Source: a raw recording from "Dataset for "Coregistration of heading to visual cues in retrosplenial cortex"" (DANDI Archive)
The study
The authors image calcium activity in mouse posterior dysgranular retrosplenial cortex, in local excitatory neurons or in incoming axons, while heading relative to a cue-bearing chamber wall changes. They ask how this cortex aligns the sense of heading with visual landmarks.

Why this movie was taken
It is one of many recordings, not chosen for what it shows, and may be uneventful. An awake, head-fixed male mouse (SKKS088, TITL-GCaMP6s, Slc17a7-Cre) is imaged by two-photon microscopy through a cranial window. GCaMP6s in excitatory neurons brightens as calcium rises with firing. A motor turns the chamber (wall and floor) around the mouse; the stars-and-bars wall pattern repeats every 180 degrees. This is the first rotation block, lit according to the protocol. Heading is 344 degrees at 0 s and increases about 20 degrees per second; full turns are completed at 18.6, 37.1 and 55.6 s. Cue positions were not recorded. One grey fluorescence panel, 1.36 µm per pixel (field about 650 µm). The 150 frames, 0.4 s apart (each averaging 4 raw frames), cover 0 to 59.6 s, an excerpt of a longer recording; timing assumes 10 raw frames/s, though the file states about 20. Sideways motion was corrected; focus shifts and bleaching were not. Contrast is fixed, with light smoothing; the picture may be rotated or mirrored.

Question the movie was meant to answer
Does the activity of individual neurons change with heading relative to the chamber, and does any pattern recur with each full or half turn?

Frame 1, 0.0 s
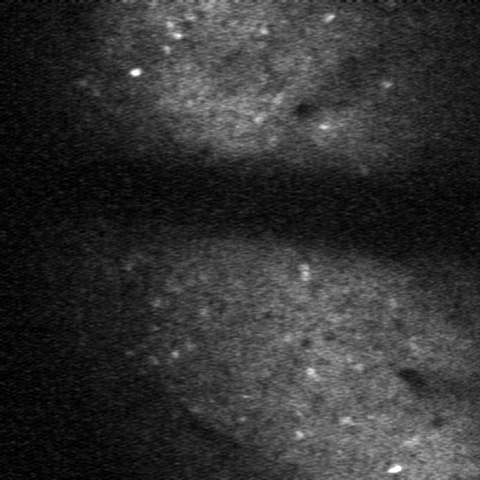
This is a patch of awake retrosplenial cortex, where excitatory neurons sit in a dense felt of dendrites and axons. Their GCaMP6s brightens as spikes let calcium in, and fades over a second or more, so at 20 degrees per second each response will be smeared and delayed across tens of degrees. In other work, retrosplenial cortex receives visual input and head-direction signals by way of the thalamus, and some of its cells fire at particular headings. Here the head is fixed and the chamber turns, so the vestibular organs report no rotation; wall cues and the moving floor must supply the change in heading. A landmark-driven cell could respond twice per turn, because the wall pattern repeats, whereas a cell that tells the two halves apart should respond once.

At 344 degrees, the population looks sparsely active. A few soma-sized spots, about 10 to 15 µm across, stand out from diffuse neuropil fluorescence, while most cell bodies blend into it. The broad dark band is probably a surface vessel shadowing the tissue, and the small dark gaps are probably vessels within it. One frame cannot separate firing cells from those with constantly high fluorescence, such as overfilled ones; only later changes can.

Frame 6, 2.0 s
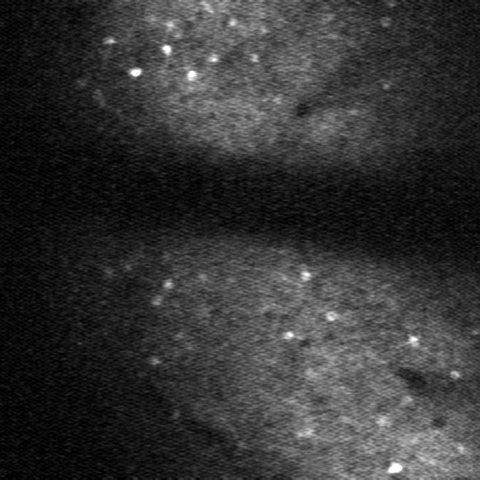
Over these 2 s the active set of neurons turns over as heading moves from 344 through 0 to about 23 degrees. Near the steadily bright cell at the side margin of the upper tissue, one neuron climbs throughout and a neighbour, barely visible at first, switches on at 1.2 s. Across the dark vessel band, another comes on at 1.2 s and one farther in only at 2.0 s. Meanwhile a few cells active at the start fade over 1 to 2 s, in keeping with GCaMP6s decay after firing stops or slows.

The staggered onsets, scattered among silent neighbours with little neuropil change, point to separate bursts rather than a population-wide surge. A focus shift is less likely, since vessels and the two brightest cells stay put; those two stay bright throughout, so they may reflect sustained firing, high baseline calcium or overfilling. Heading tuning would fit this sequence, but so would arousal, movement or spontaneous firing; only repeats on later half or full turns can decide.

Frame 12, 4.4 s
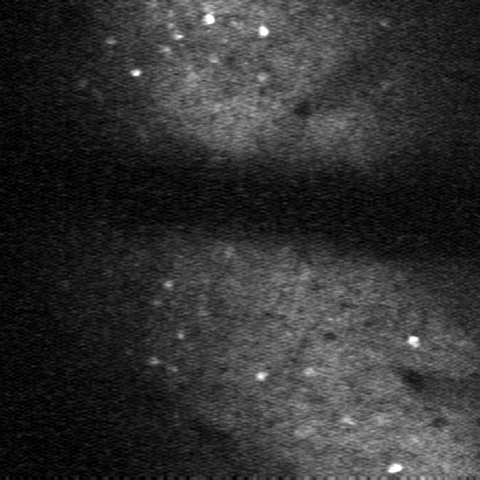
The active set of neurons turns over again as heading moves from about 23 to 69 degrees, so most cells seem to fire in bursts lasting a second or two. Both neighbours of the steadily bright cell fade, one by about 3.2 s and the other more slowly. Across the vessel band, the recently active cells also sink into the neuropil at different rates, as expected if their firing stopped at different times and calcium was then cleared.

New cells replace them. Two on the far side of the band from these are strong by 3.6 s, and another in the lower tissue appears only at 4.4 s. A cell near the small lower vessel instead brightens and stays bright, suggesting sustained firing. Some faint responders look like rings, because GCaMP6s is largely excluded from the nucleus.

Neuropil and vessels change little, arguing against a global surge or large focus shift. The sequence fits staggered heading preferences, but a single pass cannot exclude spontaneous or movement-related bursts. Return near these headings around 11 to 14 s (half turn) and 21 to 23 s (full turn) will test it.

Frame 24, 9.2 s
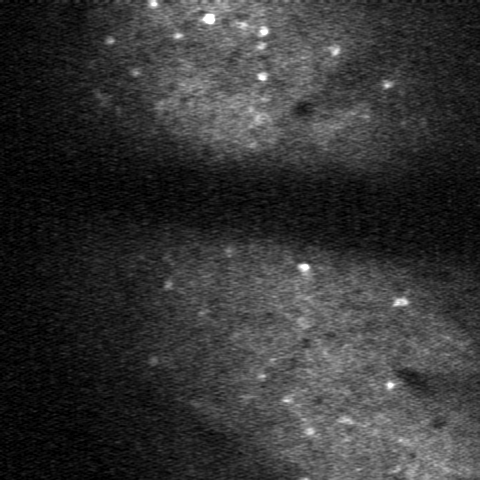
The population hands activity on to another set of neurons as heading moves from about 69 to 162 degrees. The neuron above the small lower vessel fades into the neuropil by about 6.8 s, so its apparently sustained firing was just a longer burst. The two steadily bright cells of the opening seconds, at the lower tissue edge and the upper side margin, also lose much of their signal. That argues against overfilling and for firing that slowed as calcium was cleared. Only one of the brightest cells, in the upper tissue, holds its level throughout; it switched on only at 3.6 s, so it is probably firing steadily, though its signal sits at the display ceiling and could hide changes.

Onsets are staggered again. A cell beyond the dark band is strong by 6.8 s, and one at the band's margin is faint at 6.8 s but intense by 7.6 s. Both remain bright to 9.2 s, probably through continued spiking plus slow GCaMP6s decay. Another beside the small vessel appears only at 9.2 s.

In the upper tissue, a neuron that dimmed after 4.4 s re-brightens at 9.2 s, showing that cells can fire again less than half a turn later. That need not be heading tuning. The half-turn comparison begins now.

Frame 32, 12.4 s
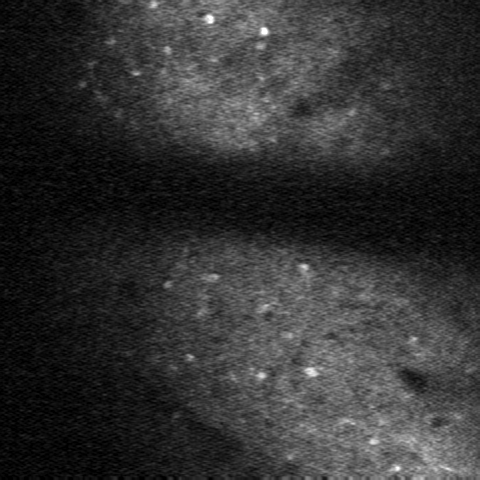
Many neurons become active together as heading moves from about 162 to 225 degrees. Around 9.6 s nearly twenty somata on both sides of the dark band brighten within about 0.8 s, and the neuropil rises by about 10%, so this looks like a shared episode of activity, perhaps driven by movement or arousal, with a small depth shift possible. Below the band, one neuron peaks at 10.0 s as a larger neighbour turns on; that neighbour is still bright at 12.4 s. A third strengthens by 10.8 s, then declines. A soma touching the cell at the band's margin joins it by 10.0 s, and both dim together, which probably reflects overlapping bursts with slow calcium clearance.

An upper-tissue cell and the cell beside the small vessel lose most of their signal within 1 to 2 s, whereas the re-brightened upper neuron stays intense to 12.4 s.

These headings lie half a turn from those at 0 to 3 s. The neuron that peaks at 10.0 s also fired at 1.2 to 2.0 s, about 165 degrees earlier, and its larger neighbour was moderately bright at 0 s, so both are candidate half-turn repeats. But most cells recruited here were quiet then, and a shared episode could produce the coincidence. The full-turn comparison starts at 18.6 s.

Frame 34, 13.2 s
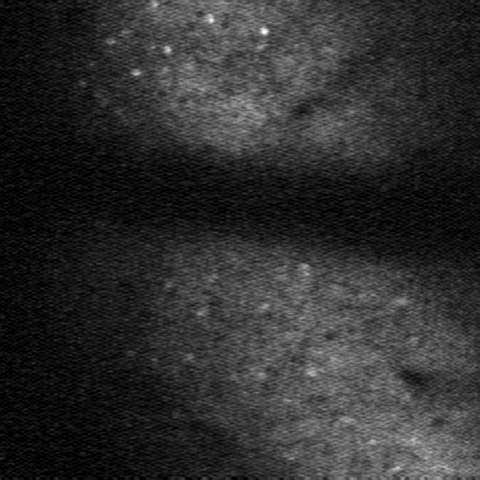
The shared episode of activity subsides as heading moves from about 225 to 240 degrees. Most active neurons dim together: the large neuron that was bright at 12.4 s, its smaller neighbour, the cell at the band's margin and several near the lower tissue edge lose about a third to a half of their signal by 13.2 s, and upper cells begin to fall too. The neuropil sinks back by 5 to 9%, toward or below its level before 9.2 s. GCaMP6s decay after a common drop in firing would explain this, and the thin process at the lower edge could fade for the same reason, since dendrites and axons also carry the indicator.

A depth shift could exaggerate the losses, but the vessel gaps stay in place and the pattern of dark nuclei shows no abrupt step. Two small upper somata brighten slightly while others dim, so not every cell follows the population. Because the fade is shared, it says little about the heading preference of any one neuron.

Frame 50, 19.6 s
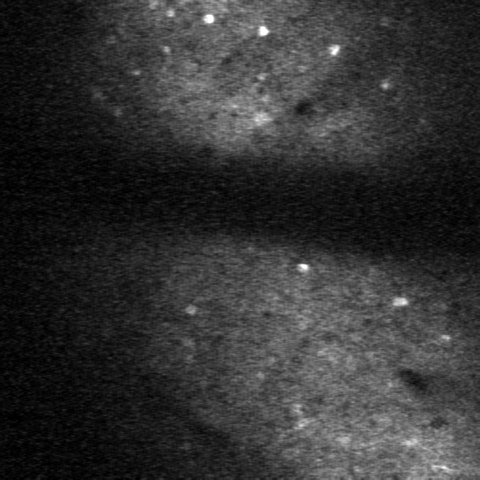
After a quiet spell, a small group of neurons takes over as heading moves from about 240 degrees through the first full turn to 4 degrees. At 14.4 s the cell at the band's margin jumps back to full brightness in one step, as does another farther along the band. Neither the margin cell's touching partner nor the other neurons that faded at 13.2 s return with them, so renewed spiking is likelier than a plane moving back. The margin cell stays bright to 19.6 s apart from small dips near 16.4 s, when many cells dim and focus may contribute; such prolonged signal argues against sharp heading tuning.

Across the band, the two brightest upper cells nearly vanish while another upper neuron peaks at 14.4 to 15.2 s. One recovers by 17.6 s and the other by about 19 s, making constant overfilling an unlikely explanation, although depth motion may exaggerate the swings. A third upper cell switches on by 17.6 s and another climbs to 19.6 s.

In the first turn the two recovering cells came on only near 55 degrees and were weak or absent at 344, so their return near 340 to 360 degrees does not fit a tight once-per-turn response.

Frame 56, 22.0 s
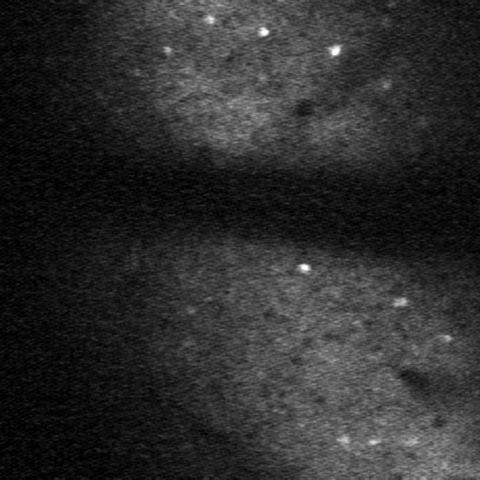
Some neurons fire anew while others fall quiet as heading moves from about 4 to 50 degrees. In the lower tissue, a soma faint at 19.6 s switches on at 20.0 s, peaks at 20.4 s and has lost about half of its signal by 22.0 s, as expected from a short burst followed by slow calcium clearance. The margin cell gets a small extra rise at 20.4 s on top of its long-lasting signal, probably renewed spiking. In the upper tissue, a small soma brightens until about 21.2 s and then fades. Of the three brightest cells, one dims and two persist.

The lower-edge process and nearby neurites also fade after 20.4 s, so a small depth shift may exaggerate the declines.

These headings match 1.0 to 3.4 s of the first turn. The margin cell was near background then, and the two persistent upper cells were dim too, so all three argue against a simple full-turn repeat. The small upper soma that peaks here was also bright then, which makes it a loose candidate, though its earlier response was much stronger.

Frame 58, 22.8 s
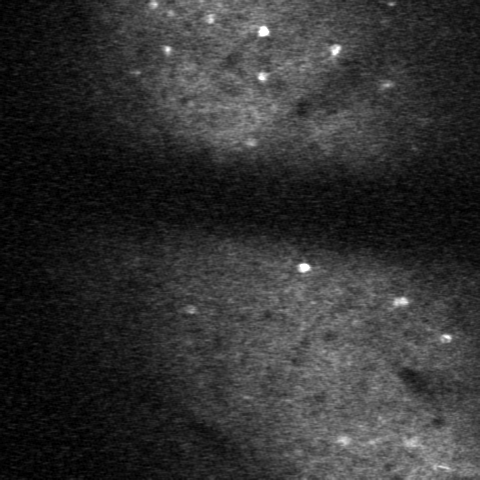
Several neurons probably begin firing as heading moves from about 50 to 66 degrees, although a change in depth contributes. In the upper tissue, a soma lost in the neuropil at 22.0 s is faint at 22.4 s and intense at 22.8 s, a steep climb that fits a burst loading GCaMP6s with calcium. A second soma, at the upper margin of the dark band, shows only at 22.8 s, as does one at the tissue's upper edge. Across the band, a cell above the small vessel strengthens into a partial ring, while one lower-edge soma fades. The neuropil brightens by about 10% as well, so this may be the start of a shared rise.

The lower-edge process returns by 22.4 s and the upper vessel gap becomes smaller and less distinct, so the plane has probably shifted. Some of the shared brightening may therefore be somata coming into focus, though the opposite changes among neighbours suggest that firing differs too.

These headings match 3.4 to 4.2 s. Two upper neurons switched on then, but they are not the ones rising now, and the steep riser was still quiet, so a full-turn repeat is not supported.

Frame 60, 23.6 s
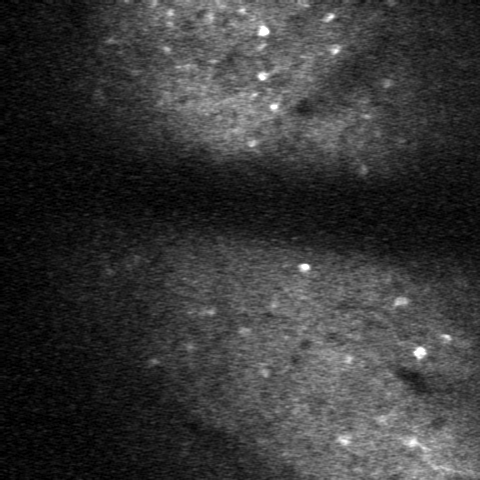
A population-wide rise in activity gathers pace as heading moves from about 66 to 82 degrees, on top of another small change in depth. A soma just above the small lower vessel is near background at 23.2 s but intense at 23.6 s, while the vessel beside it barely changes, so a burst of spikes is the likelier cause. Beside the upper vessel another soma is on by 23.2 s and persists, and several near the upper edge climb. The soma that rose steeply at 22.8 s stays intense, while another of the bright upper cells dims.

At 23.6 s many faint somata also emerge on both sides of the band, and the neuropil gains a further 11 to 12%, so firing has probably become more widespread, as it might with movement or arousal. The pattern of dark nuclei also changes here and the lower-edge soma now seems continuous with a long neurite, so some of these cells may have come into the plane.

These headings match 4.2 to 5.0 s, when a cell above the lower vessel was also bright. That was a neighbour about 19 µm away, which is still quiet now; the cell lighting up now was silent then. Neither repeats after a full turn.

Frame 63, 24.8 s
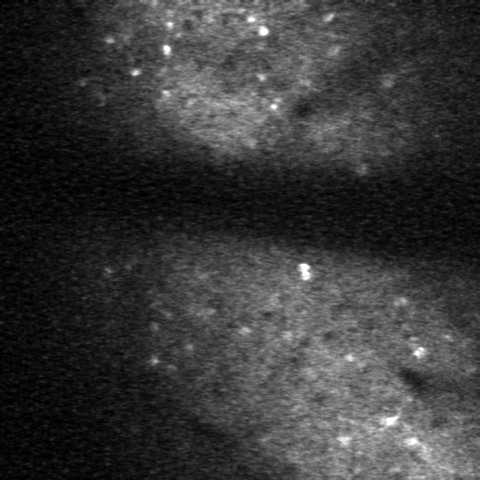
Activity keeps spreading through the population as heading moves from about 82 to 105 degrees. In the upper tissue, one soma strengthens at 24.0 s and stays intense, a second switches on at 24.4 s and a third near the upper edge is clear by 24.8 s, while several recently bright cells dim. The number of active somata and the lower neuropil are both still rising, so individual bursts with their own timing ride on a shared surge.

Across the band, a soma touching the margin cell turns on within one step at 24.4 s. It is the one seen by 10.0 s, about 80 degrees further round, so this onset fits neither a full- nor half-turn repeat. A lower neuron becomes intense along with a tapering process, probably a dendrite, although a small focus shift could contribute.

The cell above the small lower vessel dims from 24.4 s and becomes ring-like, as expected when the indicator is excluded from the nucleus. Its close neighbour, the one that was bright at 4.4 s, is only beginning to show at 24.8 s, at least 20 degrees later than its bright phase in the first turn, so it gives no clear full-turn repeat.

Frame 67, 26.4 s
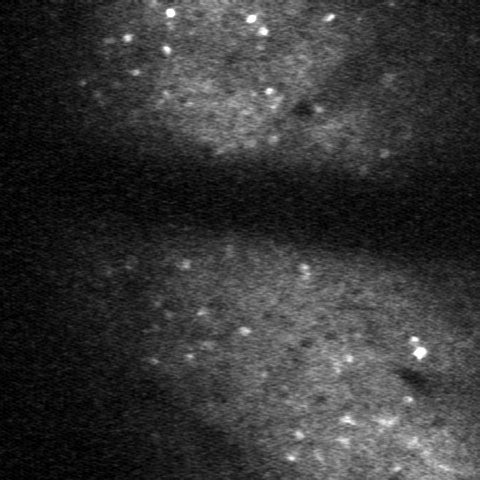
Activity reaches its broadest extent so far as heading moves from about 105 to 135 degrees, with more somata lit near 25.6 s than at any earlier moment, even as some cells fall quiet. Beyond the dark band, a soma near the tissue's upper edge switches on at 25.2 s and stays intense. One by the upper vessel follows at 25.6 s, and another farther away at 26.0 s. These staggered onsets, with both vessels holding position, favour firing over a large focus shift, although the lower dendrite-bearing cell loses its tapered outline, so some depth motion remains possible.

The margin cell and its partner dim steadily together, as expected if spiking slowed and calcium cleared. At the matching headings of the first turn (6.2 to 7.8 s) the margin cell was brightening, so it argues against a full-turn repeat.

The cell above the small lower vessel fires up again, intense by 26.0 s, as its neighbour joins it from 25.2 s. That neighbour was the cell active from about 2 to 6 s; there it was fading by these headings, whereas now it is switching on, so it also argues against full-turn tuning.

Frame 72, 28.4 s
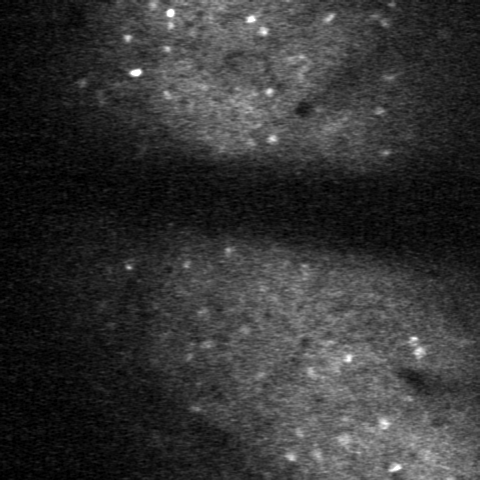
Firing passes to other neurons as heading moves from about 135 to 174 degrees. At the side margin of the upper tissue, the cell that was steadily bright in the opening seconds fades to a moderate level until 27.6 s and is intense by 28.0 s, while its neighbours hold steady or fade. Such a steep, isolated rise fits a spike burst better than a focus shift. A lower-edge soma climbs more gradually from 26.8 s, and one beside the dark band is clear by 27.2 s.

The cell above the small lower vessel dims mainly after 27.2 s, as calcium is probably cleared following its second burst. Some lower-edge neurites are lost too, so slight depth motion may contribute there.

These headings match 7.8 to 9.8 s. The margin cell of the lower tissue, intense then, now sinks almost into the neuropil, further weakening a full-turn repeat for it. The upper cell that fires at 28.0 s was fading at these headings in the first turn, and the upper neuron that re-brightened at 9.2 s is a different one, so there is no full-turn candidate here.

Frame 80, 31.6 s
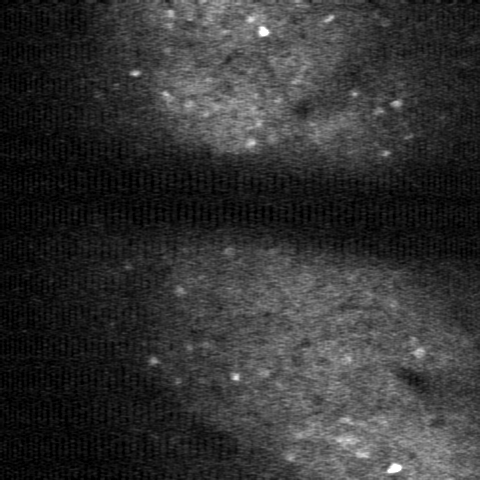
The population again hands activity to different neurons as heading moves from about 174 to 237 degrees. Above the small lower vessel, the smaller cell of a touching pair peaks at 28.8 s, while the larger stays intense to 30.4 s and dims by 31.2 s, as expected if their bursts overlapped and calcium then cleared. Farther from that vessel, a soma switches on at 30.0 s and fades gradually. In the upper tissue one cell climbs to intense by 30.0 s and persists, while neighbours fade; two small somata beyond the upper vessel strengthen late.

These opposite changes favour local firing, although slight depth motion probably contributes, and the growing striped interference makes faint cells unreliable.

In the matching first-turn interval, 9.8 to 13.0 s, the leading small and large neurons lay in mid-tissue, more than 100 µm from this pair, and they are nearly silent now. The vessel pair in turn was almost silent then. Neither group repeats after a full turn.

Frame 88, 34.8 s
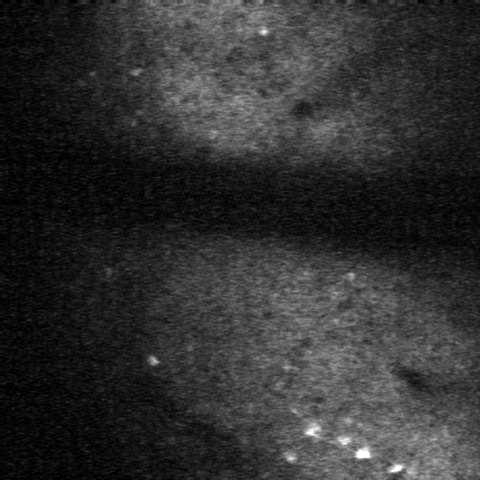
Activity becomes concentrated in a small cluster of neurons at the lower tissue edge as heading moves from about 237 to 300 degrees, while most cells elsewhere go quiet. In that cluster, one soma emerges from the neuropil by 32.8 s and climbs to 34.4 s, staying intense at 34.8 s. A neighbour that flickered at 32.0 s strengthens mainly after 33.6 s, whereas another that rose at 32.0 s has faded and the brightest edge cell only dips slightly. These different time courses among close neighbours favour separate bursts over a shared focus change.

The pair above the small lower vessel and the small somata beyond the upper vessel sink into the neuropil by about 33.2 s, probably as spiking stops and calcium clears. The brightest upper cell dims later. The upper vessel gap sharpens, so slight depth motion may exaggerate the losses.

These headings match 13.0 to 16.2 s. Two bright upper cells nearly vanished then too, but the edge cluster was dim and the margin cell lit up at 14.4 s; now the cluster is active and the margin cell silent, so the active set does not repeat.

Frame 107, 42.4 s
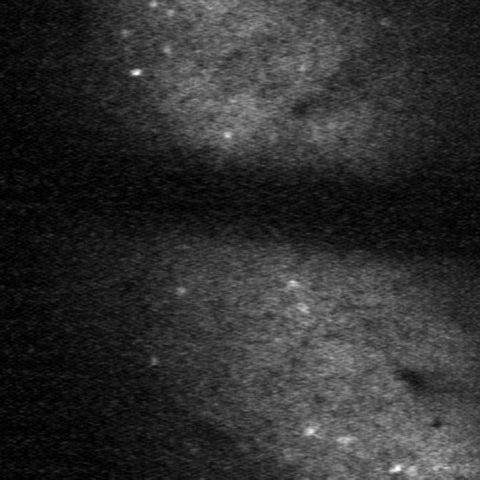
The population shifts from the lower-edge cluster to upper-tissue neurons as heading passes from about 300 degrees through the second full turn to 87. One upper soma is intense by 35.6 s and fades mainly after 39.6 s. Its neighbour at the side margin is intense by 36.4 s and persists, and others nearby peak around 40.0 s.

Around 40.0 s a lower-tissue neuron also flares, then fades by 41.2 s and is gone at 42.4 s, as expected for a brief burst followed by calcium clearance. Two others appear only at 42.4 s. The cluster's cells quieten at different times, favouring separate decays, although a new vessel gap by 41.2 s suggests a depth shift that may exaggerate later losses.

The two upper cells that recovered at 17.6 to 19.6 s, one turn earlier, are different neurons and stay quiet now. The first soma seen here was bright at these headings in the opening turn and weakly so in the second, making it a loose once-per-turn candidate; its neighbour was bright in the first turn but dim throughout 18.6 to 22.8 s, so it fails. The cells above the lower vessel are silent at 41.2 and 42.4 s, although one of them flared there from 74 to 81 degrees a turn earlier.

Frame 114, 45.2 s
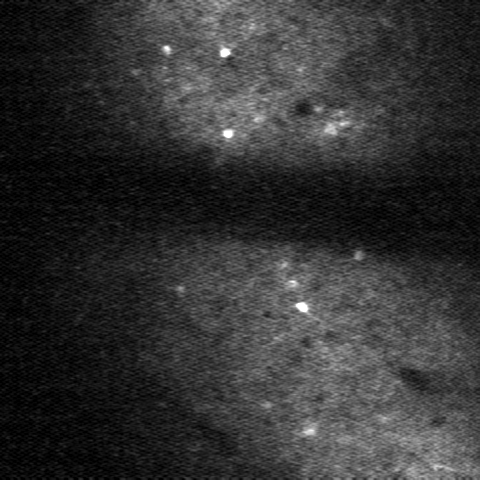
Firing passes to a few scattered neurons as heading moves from about 87 to 141 degrees. A soma at the upper margin of the dark band climbs from 42.4 s to intense by 43.2 s and stays bright, as does one in the tissue across the band, where a thin process, probably a dendrite, becomes visible by 45.2 s. Another upper soma is faint at 44.0 s and intense at 45.2 s, while small sources beside the upper vessel strengthen late. Sustained spiking with slow calcium clearance would explain the long responses.

Meanwhile the lower-edge somata fade by about 44.4 s and a brief upper-tissue burst subsides. The small lowermost vessel gap also weakens, so slight depth motion may contribute.

These headings match about 5.3 to 8.1 s and 23.9 to 26.7 s. The three neurons that dominate now were near background in both intervals, and the soma emerging at the lower band margin lies about 29 µm from the cell that lit up at 7.6 s. They therefore argue against full-turn repeats, unless depth drift has brought new cells into the plane. One small soma touching the upper vessel gap also brightened near 136 degrees a turn earlier, so it alone is a loose candidate.

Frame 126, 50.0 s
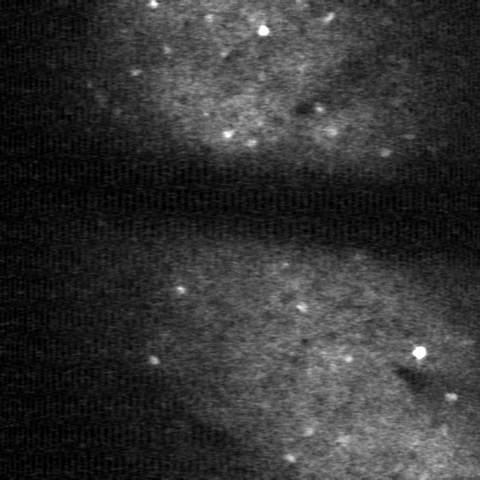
Firing passes from one group of neurons to another, and then broadens, as heading moves from about 141 to 235 degrees. Across the dark band, the emerging soma near the lower margin is bright by 46.0 s and fades from 48.4 s, as expected for a short burst followed by calcium clearance. The dendrite-bearing cell nearby stays intense to 49.2 s but drops sharply by 50.0 s.

Above the small lower vessel, a soma absent at 48.4 s appears at 49.2 s and is intense at 50.0 s. In the upper tissue, one long-active cell sinks from 48.4 s while another switches on at 49.2 s. About ten somata rise within 0.8 s around then, some of which were last bright in the surge that began at 23.6 s. A shared change of state, such as movement or arousal, would explain the common onset. The lower-edge process and lowermost vessel gap disappear too, so depth motion probably adds to both gains and losses.

The vessel cell first fired at 23.6 s, near 80 degrees, and was silent throughout the first turn, so this onset near 215 degrees is no once-per-turn repeat.

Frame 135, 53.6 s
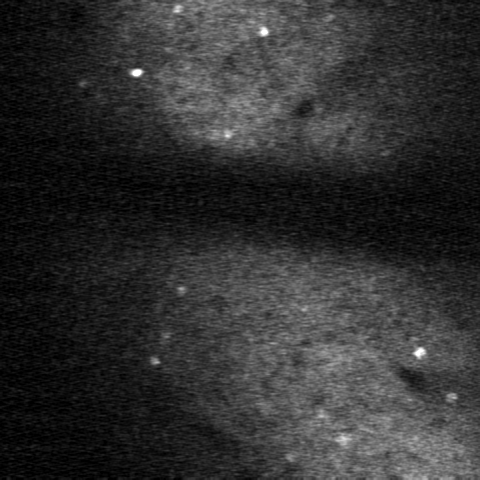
Activity contracts to a few persistent neurons as heading moves from about 235 to 305 degrees, while a handful of others fire briefly. The cell above the small lower vessel stays intense to about 52.8 s and then begins to dim. A neighbour across that vessel and a soma nearer mid-tissue peak around 51 s, then fade. Another lower-tissue soma flares only at 52.4 s and has nearly gone by 53.6 s, as expected for a short burst and calcium clearance. In the upper tissue, one soma is strong by 51.2 s and stays intense, while the small cells beside the upper vessel fade. Both vessel gaps hold position, favouring firing changes, although a slight depth shift may contribute to the widespread late dimming.

One turn earlier, the pair above the lower vessel had sunk by 33.2 s and the lower-edge cluster was active by 34.8 s. Now the vessel cell outlasts that heading and the cluster stays weak, so neither supports a tight full-turn repeat. The population also fell quiet near these headings on both earlier turns, but the episodes that ended there had begun at very different headings, near 170, 66 to 80 and now 212 degrees, so heading need not be what ends them.

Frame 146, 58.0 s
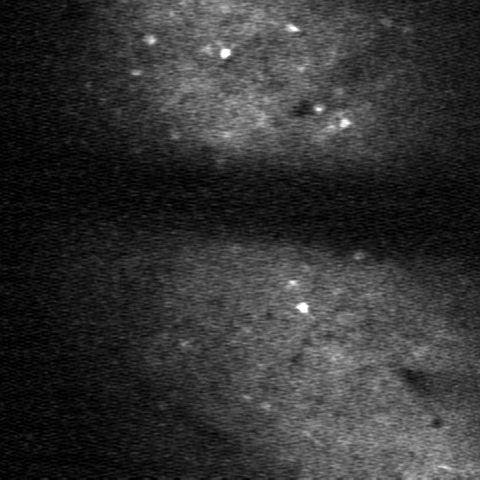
The population hands activity to another set of neurons as heading moves from about 305 degrees through the third full turn to 31, but most of them have fired before. In mid-lower tissue, the dendrite-bearing cell is faint at 54.4 s, intense by 55.2 s and stays so, with its thin process showing again. Its neighbour nearer the band follows by 56.0 s. Beside the upper vessel, three small somata switch on by 56.0 s, and another upper neuron goes from inconspicuous at 57.2 s to intense at 58.0 s. Meanwhile the cell above the small lower vessel fades by 55.2 s, and the bright upper cells dim. These opposite trends favour local bursts, although the lowermost vessel gap's return suggests a small depth shift too.

These are the same neurons that came on together between 42.4 and 45.2 s, at about 90 to 140 degrees. They now return near 325 to 25 degrees, so a shared state, common input or a return to the same imaging plane groups them better than heading does. Most were silent at these headings one turn earlier, and the soma touching the upper vessel gap, a loose candidate at 136 degrees, now fires far from it. All of this argues against tight full-turn tuning.

